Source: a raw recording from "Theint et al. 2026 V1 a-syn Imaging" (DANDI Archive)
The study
Alpha-synuclein aggregates form in cortical neurons in Lewy body dementias, which also impair visual perception. Thy1-jRGECO1a mice received alpha-synuclein pre-formed fibrils (which seed aggregates) or a control solution in primary visual cortex (V1), and were imaged awake through a cranial window over the following months.

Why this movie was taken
It is one of many recordings made to compare spontaneous and visually evoked activity between treatments and over time. Mouse 465, awake and head-fixed, 1 month after injection; the file does not say which injection. Two-photon imaging, upper layers of V1. jRGECO1a brightens in neurons and their processes when they fire; it does not report aggregates. Left: fluorescence. Right: rise above baseline (dF/F against each pixel's 30th percentile, 0 to +78%), same field; faint flickering grain is photon noise. By protocol, gratings in one of 8 directions were shown to the opposite eye for 1 s, with 3 s of gray between; onsets and directions are not in the file. Excerpt of 59.6 s, 150 frames, 0.4 s apart, each averaging 4 raw frames (10 Hz), so fast events are blurred. 1.1 µm per pixel. Sideways motion was aligned; motion in depth and bleaching were not corrected. The picture may be rotated or mirrored.

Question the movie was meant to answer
Which neurons or processes in this field change in brightness during grating presentation, when, how often, and how strongly?

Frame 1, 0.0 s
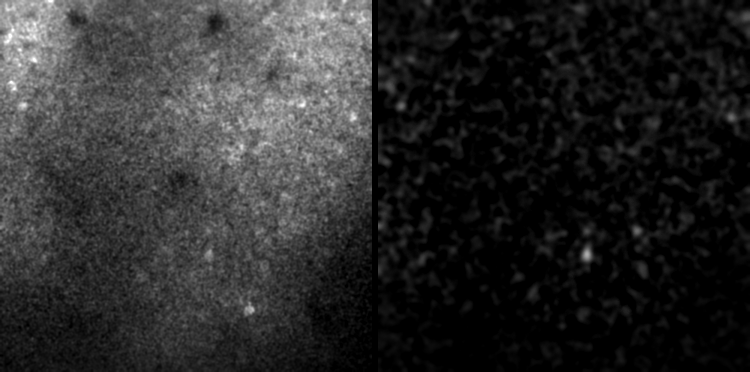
Layer 2/3 of mouse V1 is a mesh of excitatory neurons whose dendrites and axons form the neuropil between cell bodies. Spikes open voltage-gated calcium channels, calcium binds jRGECO1a, and the cell brightens within tens of milliseconds, then dims as calcium is pumped out. In V1 of anaesthetised Thy1-jRGECO1a mice the signal halves within about 0.11-0.18 s after a grating response (PMC6181368), so most of a short response can be gone one frame later. In healthy V1, many of these neurons fire mainly to gratings moving in one or two directions, while arousal and running shift the whole network. The gratings here therefore test which cells are driven, how reliably and how strongly. Alpha-synuclein seeding might alter this by disturbing synapses or excitability, but this mouse's injection is not given.

At this moment the local network is mostly quiet. Diffuse neuropil fills the field, with only scattered compact bright spots, probably small somata; the few dark patches are probably blood vessels seen end-on or in shadow. Against baseline, one compact element in the lower middle of the field is clearly raised, with weaker rises in a neighbour and in a bright spot near one edge, while the neuropil shows no coordinated increase. This looks like sparse firing, or calcium still decaying from spikes just before; without onset times, neither can be tied to a grating.

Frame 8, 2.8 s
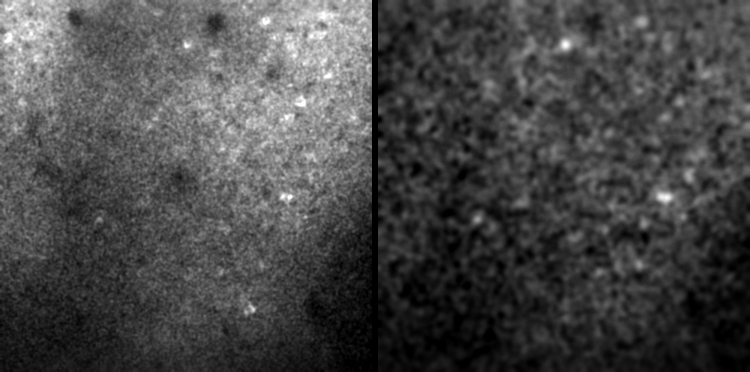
Individual neurons take turns firing, then the local network rises more broadly. The element in the lower middle fades within about 0.8 s, which fits calcium being cleared after earlier spikes. Different compact elements then brighten briefly, most for only one or two frames. One site right of centre is more persistent: it rises weakly at 0.8 and 1.2 s, is nearly back at 1.6 s, and is active again from 2.0 s, strongest now, so it probably fired at least twice. A faint ring on the opposite side looks like a soma with its nucleus excluding the sensor.

The neuropil also rises at 2.0 s, falls back at 2.4 s, and rises further by 2.8 s, alongside a strongly raised cell near the upper edge. Shared visual input or arousal could recruit many processes together. A complete fall in 0.4 s is within the indicator's reach in these mice, so 2.0 and 2.8 s are best read as two short bursts of population activity. No rise can be assigned to a particular grating yet.

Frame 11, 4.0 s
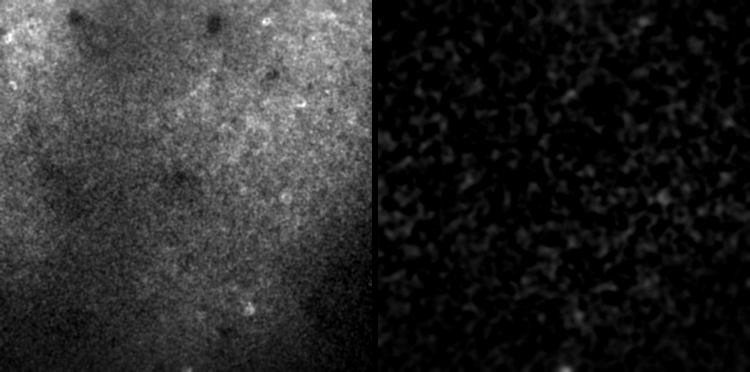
The network settles back toward baseline after its broad rise, while single neurons still fire briefly on top of the decline. The neuropil dims at 3.2 and 3.6 s and is almost flat by 4.0 s. That fall takes about 1.2 s, slower than calcium clearance alone in these neurons, so input to the neuropil probably tapers off rather than stopping at once. Near the upper edge, the cell active at 2.8 s is already dim at 3.2 s as a different cell close by brightens, which then fades by 3.6 s: separate cells firing in succession.

The persistent site right of centre weakens at 3.2 s, brightens again at 3.6 s, then falls nearly to baseline at 4.0 s, where it appears as a dim ring, suggesting a soma. It stays in the same place throughout, so the rebound is probably renewed spiking and the fall is ordinary calcium clearance. Near the lower border, another element has just brightened.

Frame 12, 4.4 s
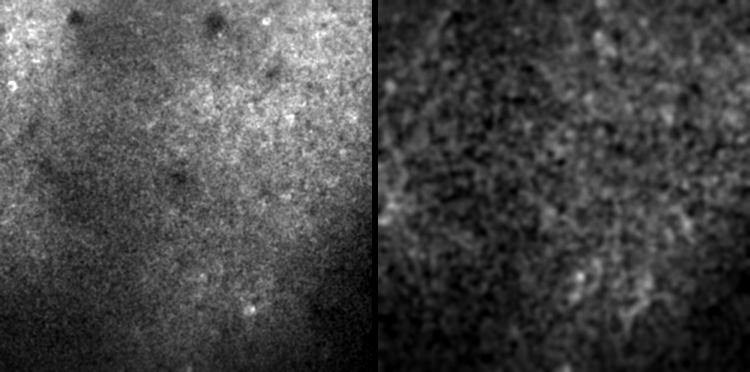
The network brightens broadly again within 0.4 s, right after settling to baseline: neuropil rises across most of the field, most clearly in the upper right and in patches lower down. Shared input or a surge of arousal could depolarize many axons and dendrites together, and jRGECO1a can rise this fast. In other V1 work, neuropil responds to gratings more reliably than single cells and also fluctuates coherently over at least 200 µm without any stimulus (PMC5519560), so a broad rise by itself does not identify the drive. The cells that lit the previous wave, including the ring-shaped soma right of centre, are no longer bright, while vessels and other landmarks stay put, so a new set of neurons is being recruited.

In the lower right, a branching, dendrite-like process stands out, probably filling with calcium. The element at the lower border is already fading. This rise follows the 2.8 s peak by only 1.6 s, so with gratings every 4 s both cannot be onset responses.

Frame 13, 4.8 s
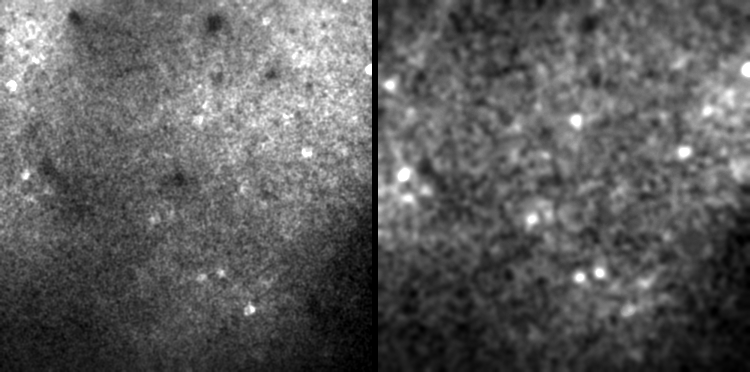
At least eight compact elements, spread from one side of the field to the other, brighten together within 0.4 s while the neuropil rises further, to its highest level so far (mean dF/F about 26%). Several were already climbing at 4.4 s, including the left-edge site, the two lower-middle elements and the site at the far left, so calcium has built up over two frames. Neurons sharing input from a grating or an arousal surge could fire almost together like this. The brightest sites are about 9-12 µm wide, the size of small somata rather than dendrites cut end-on.

Several small dark gaps, perhaps capillaries, become clearer near the upper edge and on the left. Vessels hold no sensor, so brighter neuropil around them is enough to bring them out. The dendrite-like process breaks into two blurred patches, which could be calcium clearing unevenly or a slight change of focus. The left-edge element, a faint ring before, now looks filled, as expected when a cell body brightens. Persistence or stepwise decay in place at these sites would confirm firing.

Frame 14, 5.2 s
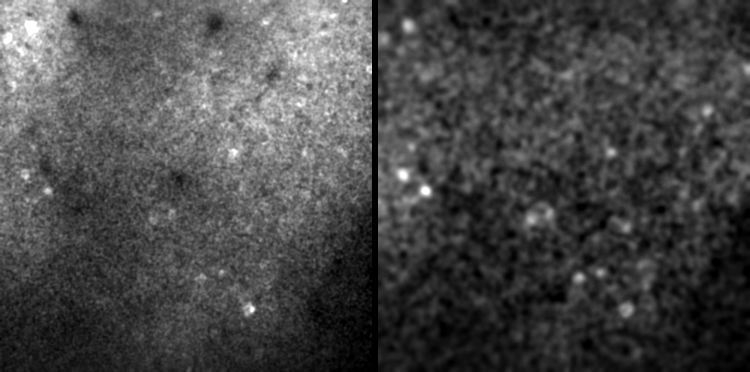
The network's broad rise begins to subside: the neuropil loses about 40% of its rise in 0.4 s, and most of the burst cells dim with it. Three of the brightest elements, two right of centre and one near the left edge, fall from about 75% to about 25-31%, close to their surroundings. In V1 of these mice jRGECO1a halves in roughly 0.15 s, so these are the losses expected if the cells stopped firing after a short burst. A different spot has appeared right of centre.

Other elements are still active or decaying more slowly. The pair in the lower middle remains in place at about half its peak. The left-edge element stays strongly raised while its neighbour brightens further, probably from spikes continuing past 4.8 s, and a ring-shaped soma at the upper left now brightens and fills. So the burst does not end everywhere at once: some neurons fire only at its start while others join or keep firing as it fades.

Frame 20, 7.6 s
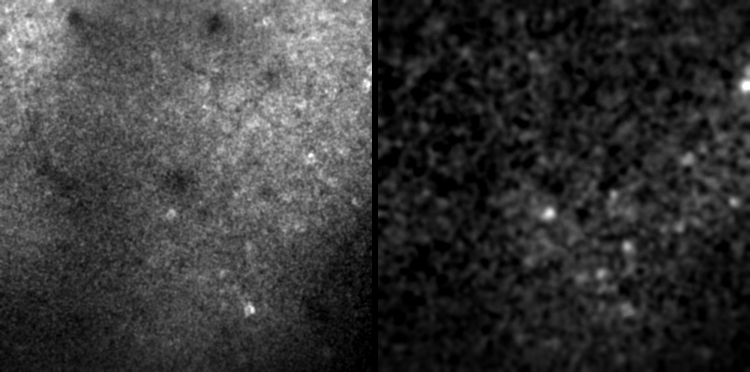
Activity in the network passes from one small group of cells to another, around a second, weaker broad rise: neuropil sinks to about 9% at 6.0 s, is back near 13% from 6.4 to 7.2 s, and is low again now. The left-edge pair decays in steps. One member has reached its surroundings by 6.4 s; the other is still raised then and returns to the level of its surroundings by 7.2 s, slower than a single spike burst would allow, so it probably kept firing at a declining rate. An elongated element in the upper half, perhaps a short stretch of dendrite, lights up at 6.0 s, is dimmer at 6.4 s and weak by 6.8 s, a brief response with a visible decay.

In the lower middle, one member of the earlier pair climbs at 6.4 s, peaks at 6.8 s and declines through 7.2 and 7.6 s, the most convincing calcium transient here. Above it, a site already raised at 5.2 s brightens again at 7.2 s and persists, probably from renewed firing. Sites at the right edge are also raised from 6.8 s on. A bright soma near the lower border stays visible throughout.

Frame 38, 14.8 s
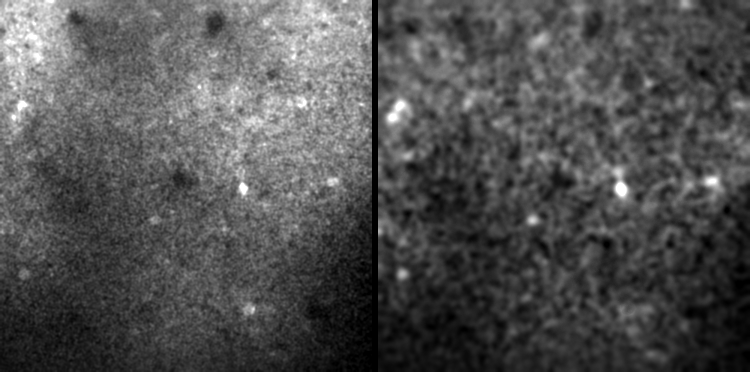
The network fires once more, quiets, stirs briefly, and then builds into a strong wave. At 8.4 s the neuropil is up and a cluster right of centre flashes, its strongest member the persistent site of the first seconds. By 8.8 s that cluster has faded and the lower-middle cell that peaked at 6.8 s is near baseline; instead two elements near the upper corners are raised, and they decay through 9.2 s to nothing by 10.0 s.

The quiet that follows is interrupted. Neuropil climbs through 11.2 s to about 13% at 11.6 s, when a left-edge cell and several others brighten, and the lower-middle cell fires again at 12.0 s. Near-silence lasts only from about 12.4 to 13.2 s, too short to say that a grating drove few cells.

From 13.6 s the neuropil rises step by step, reaching about 20% by 14.8 s, when a very bright element right of centre and a left-edge pair, at a different place from the pair of 4.8 s, are strongly raised. One member of this pair is the cell that flashed at 11.6 s. Shared visual input or arousal could recruit them together. Gradual decay at these sites would favour firing.

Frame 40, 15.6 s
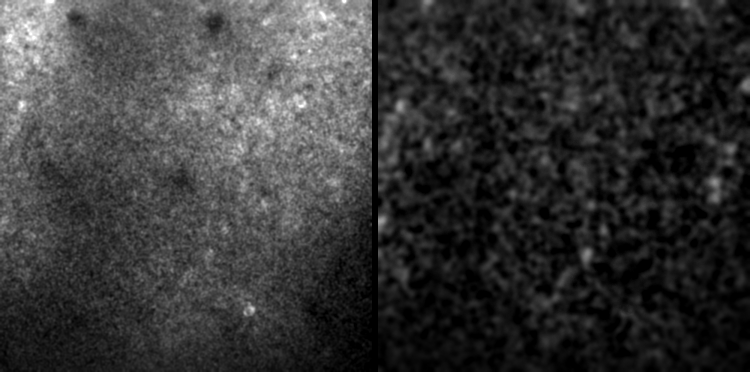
The network's rise ends within 0.8 s, and its cells dim in steps. The left-edge pair reads about 75, 63 and 34% from 14.8 to 15.6 s, both members still above their surroundings now. The very bright element right of centre falls from 78% to 43% at 15.2 s and 13% at 15.6 s. Both time courses fit calcium being cleared after a burst, the element right of centre having stopped firing sooner, so it counts as a response like the others.

Two elements in the upper central field follow a slightly later course: already rising at 14.8 s, strongest at 15.2 s, and back near the neuropil by 15.6 s. The wave therefore recruits neurons in sequence over at least 0.4 s rather than all at once. A faint oblique process appears in the lower middle, perhaps a dendrite, next to a compact site that is still raised above its quiet surroundings. The lower-border soma keeps its place, and the dark patch near the centre merely loses contrast as the neuropil around it dims.

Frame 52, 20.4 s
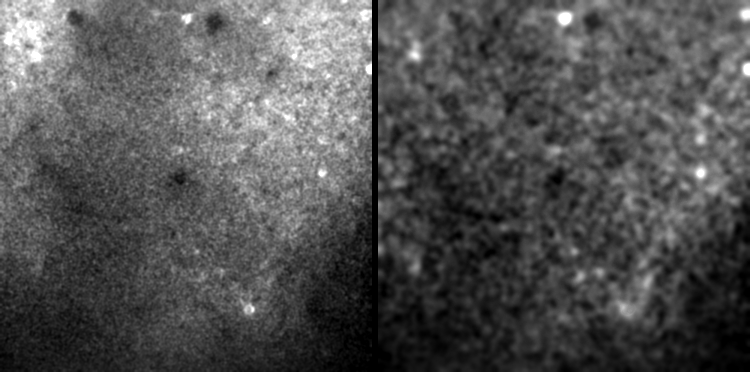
The network first goes quiet, then is recruited twice in quick succession. Neuropil is near baseline from 16.0 to 18.0 s, with one left-edge cell of the last wave still weakly raised at first. A moderate wave follows, about 11% from 18.8 to 19.6 s, which drops almost to baseline at 20.0 s; then a second, nearly twice as strong, jumps up field-wide in one step at 20.4 s. The first comes 4 s after the 14.8 s rise, as successive gratings would. The second follows 1.6 s later and needs another drive, such as an arousal surge or continuing activity.

Different cells carry each step. The left-edge element of 14.8 s brightens from 18.4 s, peaks at 18.8 s and declines through 19.6 s, a repeat response 4 s after its last. Near the lower-border soma, a dendrite-like process is raised at 18.8 s, stronger at 19.6 s and diffuse at 20.4 s, while the soma itself brightens in place, perhaps one cell and its dendrite. A compact lower-middle site also fires at 19.6 s.

New sites at the upper and right edges dominate at 20.4 s, so the stronger wave recruits its own set of neurons.

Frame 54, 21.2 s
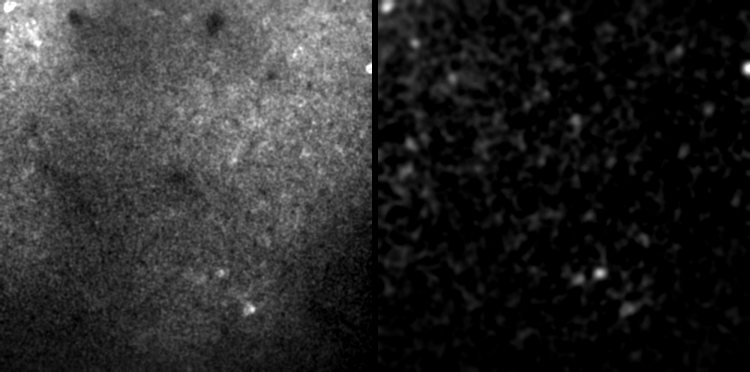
The network's strong recruitment ends within 0.8 s: mean neuropil dF/F goes from about 21% to 15% at 20.8 s and to 3% by 21.2 s. With a decay half-time near 0.15 s in these mice, even the last step is within reach of calcium clearance once shared input stops.

The most convincing response is in two neighbouring lower-middle elements, already raised at 20.4 s. They peak together in place at 20.8 s, at about 77% and 65%, then dim without vanishing, as expected for a short burst of spikes and its calcium decay. A right-edge element stays strongly raised throughout, suggesting sustained firing, though its cut-off outline limits confidence.

The upper-edge cell falls by stages, from 76% to 45% to 16%, and the brightest right-hand site drops faster, as four other right-hand elements appear at 20.8 s and fade by 21.2 s. This looks like neurons firing in succession as the wave passes. The lower-border soma stays visible and raised, peaking with the pair at 20.8 s, while its dendrite-like process breaks up and fades, leaving their link unproven.

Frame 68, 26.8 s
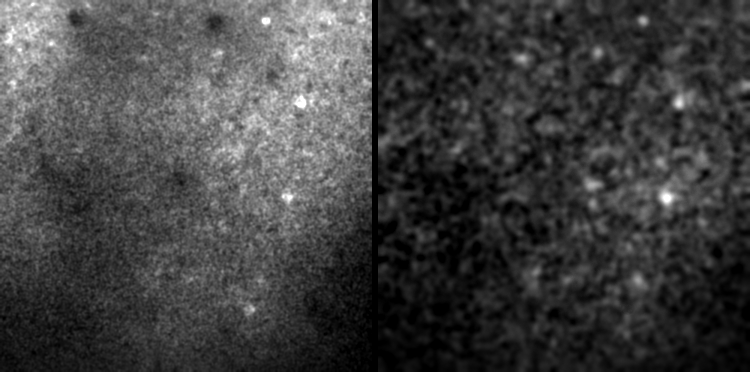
The network alternates between broad rises and near-silence while a few cells recur. Neuropil is up at 22.0 s, low at 22.4 s, up at 22.8-23.2 s, nearly flat at 24.0 s, up at 24.4-24.8 s, low from 25.2 to 26.4 s and up strongly again now. Shared input could recruit it repeatedly, with calcium cleared in each gap.

Of the lower-middle pair, one member is down to about a third of its peak by 22.0 s, brightens again in place to about 69% at 23.2 s, is lost at 24.0 s and returns at 26.0 s with its partner. At 24.8 s it is the partner that is clearly raised and the first only weakly, suggesting partly independent units. Repeated spiking at fixed sites is the simplest account, and spacing under 3 s rules out one grating-onset response each time.

A thin dendrite-like process appears briefly at 22.0 s. A ring-shaped right-hand soma is bright at 26.0 s and dimmer afterwards, and two others are strongly raised now. The right-edge element fades over about a second to near baseline by 22.4 s, as expected when sustained firing stops.

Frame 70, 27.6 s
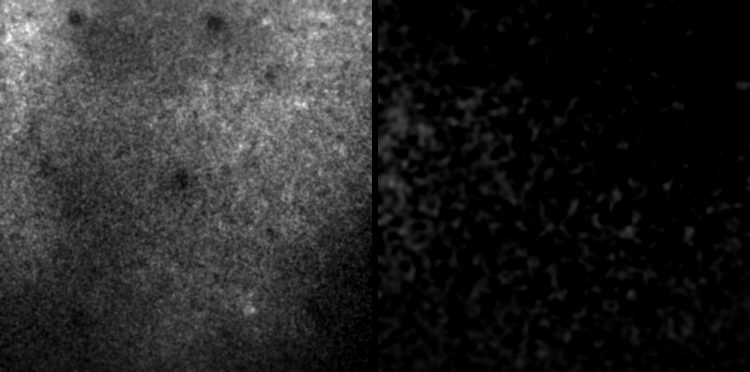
The network drops from its broad rise to near-silence within 0.8 s, at a pace calcium clearance can explain in these mice. The two right-hand cells bright at 26.8 s fall in one 0.4 s step, from 74% to 21% and from 55% to 10%, leaving a faint smudge at the lower one's site, and both are at baseline by 27.6 s. With a half-time near 0.15 s that is what a short burst of spikes leaves behind, so they count as brief responses. A bright soma near the upper edge dims at the same step, so the burst ends together in several neurons. The lower-border soma stays visible throughout.

Neuropil falls unevenly: the upper right goes almost entirely to or below baseline, while the left edge stays weakly raised, with small patches still lit there at 27.2 s. Local differences in input could do this. A right-edge element brightens at 27.2 s and is faint by 27.6 s, perhaps a brief response, though it is cut off by the border.

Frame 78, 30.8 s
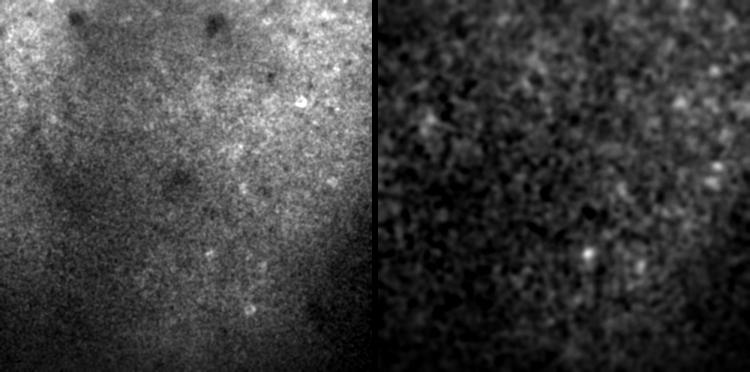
The network stays near-silent for about 3 s, then rises broadly within 0.4 s. Neuropil is at or below baseline from 28.0 to 30.4 s, apart from a faint lift at 29.6 s with a left-edge element that dims by 30.0 s and is gone by 30.4 s. At 30.8 s it is raised field-wide, strongest on the right. Shared input to many axons and dendrites would produce this. The rise falls on a 4 s series that starts at 2.8 s: in all eight 4 s stretches so far the field is brighter at these times than in the second before, which favours grating drive for this component. The 20.4 and 24.8 s rises lie outside it, so other drive is also at work.

The strongest response is a compact lower-middle element, not one of the recurring pair but a third site about 20 µm away, the same one that fired at 19.6 s. It has a weaker neighbour and several right-hand companions. An upper-right soma also shows a bright ring; it was one of the two cells raised at 26.8 s, so it has responded on successive members of the series. The lower-border soma is barely raised in dF/F: its visibility mostly reflects resting sensor, not spiking.

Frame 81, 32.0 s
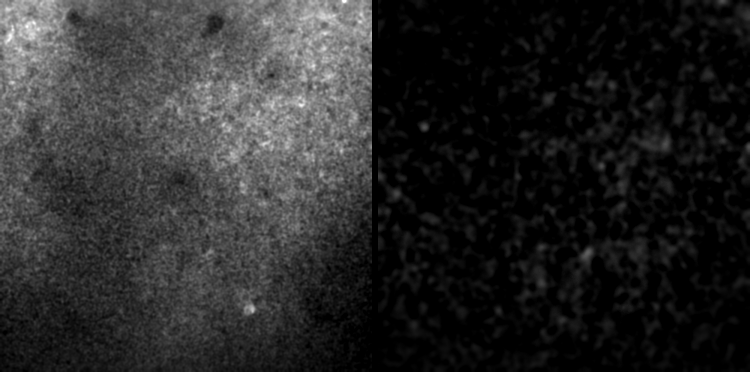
The network's broad rise lasts about a second, then ends in near-silence, with one cell outlasting the rest. Neuropil falls through 31.2 and 31.6 s, as expected when shared input stops and calcium is cleared, while the compact lower-middle element reaches about 61% at 31.2 s, is still at 41% at 31.6 s and is only faint in the same place by 32.0 s. Its weaker neighbour fades over the same steps. Staying in place, peaking and then declining make this the best firing candidate here. Its decay is slower than the indicator alone would give, so it probably went on spiking at a falling rate.

An upper-central element appears at 30.8 s, peaks at 31.2 s and persists, joined just below it at 31.6 s by another, a clear ring and so a soma; both are lost by 32.0 s. One 0.4 s step is enough for that in these mice, so they probably fired late in the wave and then stopped. The upper-right ring-shaped soma fades as its calcium falls. The lower-border soma remains visible with almost no dF/F rise.

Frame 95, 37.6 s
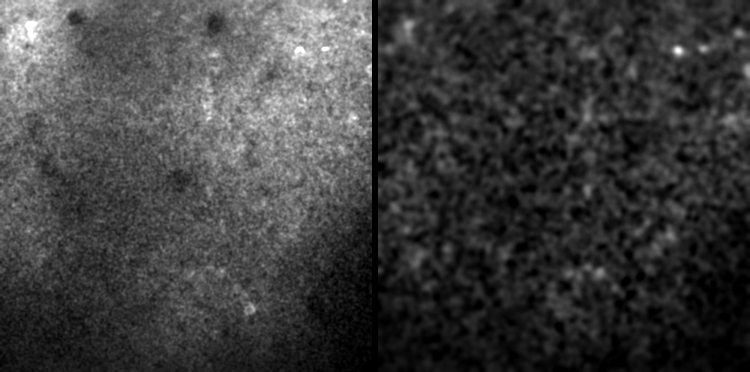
The network is recruited in three short waves separated by silence: neuropil is up at 32.4-32.8, 34.8-35.2 and 37.6 s, and at or below baseline at 34.0 and 36.8 s. Shared input or arousal could drive such waves, with calcium cleared in between. The silences need not mean inhibition, since each pixel's baseline is only its 30th percentile. The 34.8 s wave again falls on the 4 s series, 4 s after the last, while the other two do not and need some other drive.

Each wave raises a mostly different set of cells. Upper-left and upper-edge elements lead weakly at 32.4-32.8 s. At 34.8 s an upper-central element, several on the right and one lower down rise, among them the ring-shaped upper-right soma of 26.8 and 30.8 s; nearly all are lost by 35.6 s, when weak left-side elements remain. Now another upper-right soma is strongest, at about 60%, with neighbours and a right-edge element.

That soma's ring becomes visible because it is bright: at rest it barely stands out from the neuropil. The upper-central element fades from 45% to 20% to baseline over 0.8 s, as a short burst should; the soma active now has no decay yet to test it.

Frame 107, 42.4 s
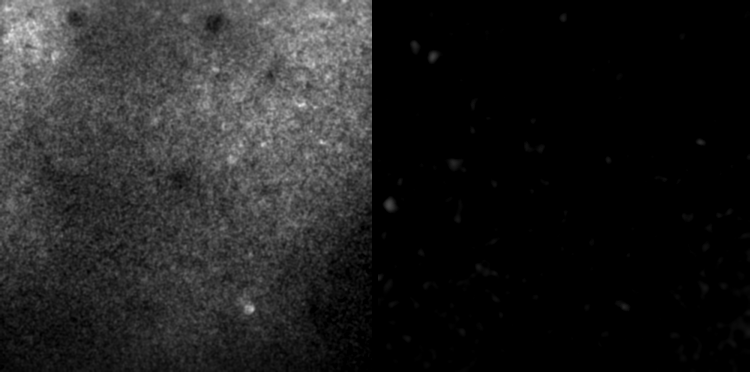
The network is recruited in several more broad waves, at 38.8-39.2, 40.8 and most strongly 41.6 s, while a few lower sites follow their own time course. One of the recurring lower-middle pair is raised at 37.6 s, sharp at 38.4 s and holds at about 40-48% until 40.4 s before fading to 22% at 40.8 s. It stays raised while neuropil rises and falls around it, and far longer than one burst's calcium would last, so it probably spiked repeatedly for about 3 s. The lower-border soma is moderately raised from 39.2 to 42.0 s, peaking near 45% at 41.6 s, when a short dendrite-like process joins it, reviving the possibility that they are one cell.

The upper-right soma dims in place at 38.0 s, brightens again to about 50% at 38.8 s and decays through 39.6 s, a convincing repeated response. The brilliant right-hand site climbs at 38.8 s, peaks at 39.2 s, is halved at 39.6 s and near baseline by 40.0 s, an ordinary calcium transient. By 42.4 s nearly the whole field is at or below baseline, so the shared input of the last wave has stopped.

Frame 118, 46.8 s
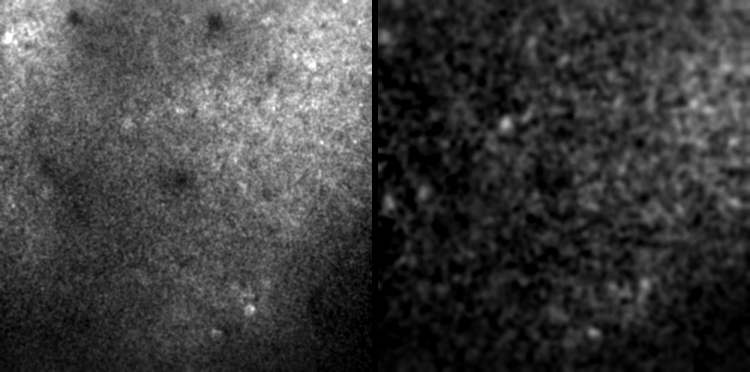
The network is recruited three times more, the last time most strongly and unevenly. Neuropil is up field-wide at 42.8-43.2 s, near baseline from 44.0 to 45.2 s, up again at 46.0 s, dips at 46.4 s, and is higher still now, most of all in the upper right. The 42.8 and 46.8 s rises fall on the 4 s series and could be grating responses; the brief one at 46.0 s lies between and needs other drive, such as arousal.

Few cells stand out. From 45.2 s two elements near the upper-edge vessel-like patch brighten ahead of the main rise; the stronger peaks at about 49% at 45.6 s, halves by 46.0 s and is gone at 46.4 s, a clear brief transient outside any broad wave. Now an element left of centre, another beside the lower-border soma and a left-edge site are up, perhaps firing, but without a visible decay.

The lower-border soma dims to a faint ring between the waves and returns brighter now, its calcium following the waves. The central dark patch stands out again as the neuropil around it brightens.

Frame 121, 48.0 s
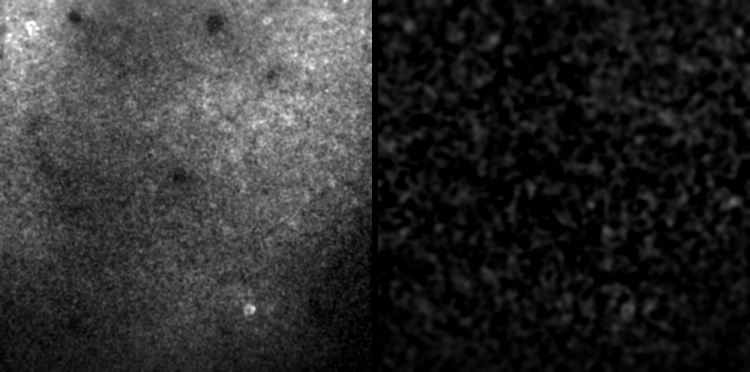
The network's strong recruitment holds for another 0.8 s, then collapses. Neuropil becomes more evenly raised at 47.2 s, stays near 13-14% at 47.6 s and drops to about 4% by 48.0 s. Since 46.8 s the wave has lasted about a second, the length of one grating, and its last step is no faster than calcium clearance allows once shared input stops.

The better firing candidates change in place: a bright right-hand site goes from 70% at 47.2 s to 42% and 8%, and one member of the recurring lower-middle pair from 52% to 34% and 7%. The lower-border soma lags, peaking near 45% at 47.6 s and still slightly raised now. A weak site near the right edge survives the collapse. A right-edge element and one near the centre peak at 47.6 s and are gone 0.4 s later, brief responses late in the wave.

In the upper left, a bright element fades by 48.0 s while a neighbouring ring-shaped soma stays visible with little dF/F, so its outline there is mostly resting sensor.

